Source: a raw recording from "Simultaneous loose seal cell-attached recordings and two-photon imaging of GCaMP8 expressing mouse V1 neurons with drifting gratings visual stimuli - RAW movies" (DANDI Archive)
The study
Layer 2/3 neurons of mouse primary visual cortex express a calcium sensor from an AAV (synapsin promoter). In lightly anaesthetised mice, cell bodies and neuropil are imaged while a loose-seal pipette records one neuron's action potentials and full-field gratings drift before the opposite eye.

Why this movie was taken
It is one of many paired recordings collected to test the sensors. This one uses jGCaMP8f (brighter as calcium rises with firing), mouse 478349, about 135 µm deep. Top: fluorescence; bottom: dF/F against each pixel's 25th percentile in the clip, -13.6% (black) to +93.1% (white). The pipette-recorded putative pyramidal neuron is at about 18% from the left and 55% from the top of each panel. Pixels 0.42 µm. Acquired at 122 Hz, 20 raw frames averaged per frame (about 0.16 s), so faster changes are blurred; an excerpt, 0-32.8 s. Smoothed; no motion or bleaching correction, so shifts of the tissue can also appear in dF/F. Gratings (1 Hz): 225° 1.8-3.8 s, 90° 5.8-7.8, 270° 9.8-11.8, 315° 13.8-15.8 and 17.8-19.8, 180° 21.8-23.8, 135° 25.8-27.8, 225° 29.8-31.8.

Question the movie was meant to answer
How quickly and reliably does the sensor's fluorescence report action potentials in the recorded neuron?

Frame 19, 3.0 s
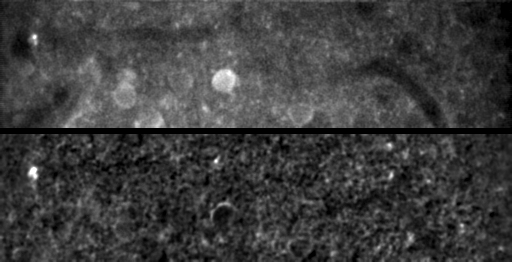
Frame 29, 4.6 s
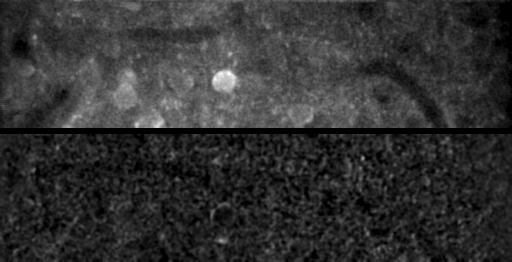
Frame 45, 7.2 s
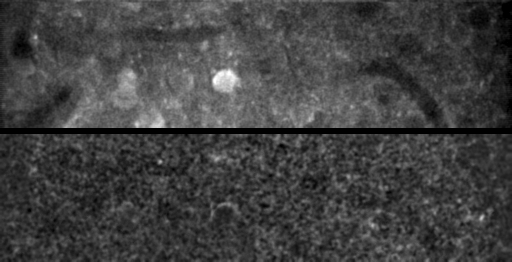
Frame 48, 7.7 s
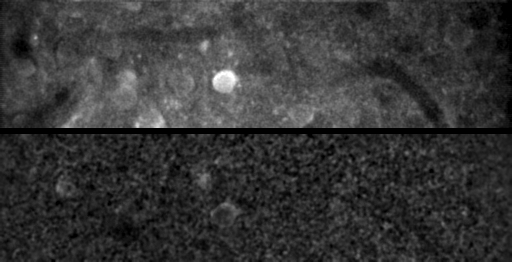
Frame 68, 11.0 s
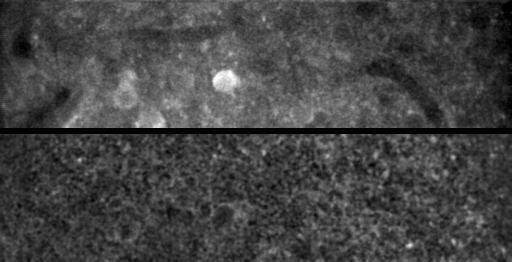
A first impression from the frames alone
A spot beside the recorded neuron lights repeatedly at one place, with its spike trains but also when the soma is dim. In the close-ups a small spot appears at nearly the same position at 1.8, 16.7, 21.5 and 32.8 s. The notes treated these as separate: a punctum at about 17 s and 'dendrite bases' at 21.5 s. Two of the times follow spike trains from the recorded neuron (four spikes at 1.7 s, ten up to 21.3 s). At 16.7 s the pipette logged only one spike and the soma showed no distinct transient, yet the spot was conspicuous. At 32.8 s no recorded spike is noted. One inference is a thin basal dendrite of this neuron, where high surface-to-volume ratio makes a single spike visible that the soma hides, with extra local synaptic or dendritic events. The alternative is an unrelated bouton lying against the cell. If it is dendrite, it would be a better single-spike reporter than the soma. Identity of the four spots is my reading of position by eye.

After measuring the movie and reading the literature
Flashing dot beside neuron, owner unknown
A tiny dot about 4 µm from a recorded mouse neuron flashes repeatedly, but in this clip it missed 5 of the neuron's 8 spike trains and 8 of its 9 single spikes and was brightest when the neuron was silent, so it is not a reliable spike reporter, though whether it belongs to this neuron or another is not settled.

What is missing comes first. Whether this dot belongs to the recorded neuron needs spike-triggered averages at 122 Hz and a z-stack. Neither is available, so its identity is inferred.

Seen: among the axons and dendrites beside the soma sits one compact dot, about 4 µm from its edge and 1.6-2.1 µm wide as imaged. It lights at all four times the reader named and at three weaker ones. Fitted centres spread by up to 0.66 µm, and residual tissue shift explains part of that. The reader's observation stands.

The proposed reading, a thin dendrite that reports single spikes better than the soma, does not. Using one window for every spike group, the dot lit after 1 of 9 single spikes and 3 of 8 multi-spike groups. Three of its 7 events had no spike shortly before, including the largest, over a second after the last recorded spike. Coincidence with spikes was not significant for any window tried (p at least 0.085). A soma-linked process, probably a basal dendrite, passes about 2.5 µm from the dot, not through it.

Several measurements cut the other way. The three groups with a response include the two largest trains, of 10 and 6 spikes. In frames when the soma is bright, the dot rises more than control discs at the same distance (none as high; top 2% after dropping the two best frames). Light from the nearby dendrite may contribute. The traced dendrite is itself weak in several trains, the ten-spike one included, so silence in a thin structure is not proof. Two late single spikes were followed by small rises. Yet timing within trains is poor: the dot leads the soma at 25.1 s and is near baseline at the soma's peak.

Flickering dots are ordinary. Five of 5 movies contain them, 100 in all, and about 5 of 100 track the recorded cell, which is what chance gives; one near the recorded soma in another movie does track it. I therefore favour another cell's bouton at about 60%, with a spine of the recorded neuron at 25% and a process of the active neighbour at 8%.

Could processing have made it? Averaging 20 frames and smoothing cannot create a dot at one place, but they set a floor on its width, hide the order of dot and spike, and weaken brief flashes. This is single-plane imaging, so structures at slightly different depths can look adjacent. The 33 s excerpt gives only 7 events. Rigid registration removed shifts of about a pixel.

The nearest opened paper, a review, already describes bouton signals and local spine signals; the passages read in the source paper analyse somata and mention strong neuropil signals. What remains is one unlabelled example, and the claim goes no wider than this dot.

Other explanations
(1) Spine of the recorded neuron's basal dendrite, driven mainly by synaptic input, about 25%. For: 2.5 µm from the traced dendrite, right size, soma-linked rise above controls, lights in the biggest trains. Against: no rise near 3.0 s while the shaft rose (difference 0.10, z 2.3); at 25.7 s the difference is not significant (z 1.1); no neck seen.
(2) Dendrite shaft of the recorded neuron that reports single spikes (the reader's idea), about 3%. Against: 1 of 9 single spikes, 3 of 7 events without spikes, off the traced process. Caveat: that process itself passes z=3 as a mean only at 1.7, 2.2, 2.8 and 25.2-25.7 s, not in the ten-spike train (mean z 0.8), so missing trains does not by itself rule out a thin process. Weak rises follow the spikes at 30.3 and 31.0 s (mean z 2.4 and 2.9).
(3) Process of the active neighbouring cell at (125,97), about 8%. For: correlation 0.37 (p<0.005), 0.23 (p=0.016) without the last frames. Against: no clear response when that cell peaks near 15.9 and 30.8 s.
(4) Motion, noise or light from the soma, about 2%. Against: compact, same place, bright when the soma is flat.

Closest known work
Nearest opened: PMC6664352 (passages), a review: boutons give reliable fast transients with each action potential of their own cell, spines give local synaptic events. Same kind of event; it has no such dot beside a pipette-recorded soma. Left as new: only this one unlabelled example.
PMC10060165 (passages): same data and sensor, somata analysed.
PMC8979587 (passages): layer 2/3 branches where back-propagating spikes evoke no calcium, in slices, mostly higher-order branches; keeps rivals 1-2 possible.
PMC8060029 (passages): paired recordings in V1 with GCaMP6, neuropil treated as contamination.
PMC5792425 and PMC5519560: abstracts only, not opened.

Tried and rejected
My first version claimed failure in most trains partly from frames 129-131 of the ten-spike train, leaving out frame 132 where the dot was bright (0.42); with one fixed window that train counts as a response, as does 25.2-25.7 s through frame 154. The gain prediction in a check is therefore not used. Position agreement was overstated (0.5 µm; the raw spread is 0.66 µm).
Grating link: 6 of 7 events began in blank periods and 1 in the first grating frame; too few for a claim. Shared axon with (44,90): co-active only at 32.3 s. Lagged correlation with soma: maximum 0.20 at zero lag. Raw correlation with soma equals that of same-distance pixels (0.27 vs 0.28), local-contrast correlation is in the top 4%. First registration attempt failed.

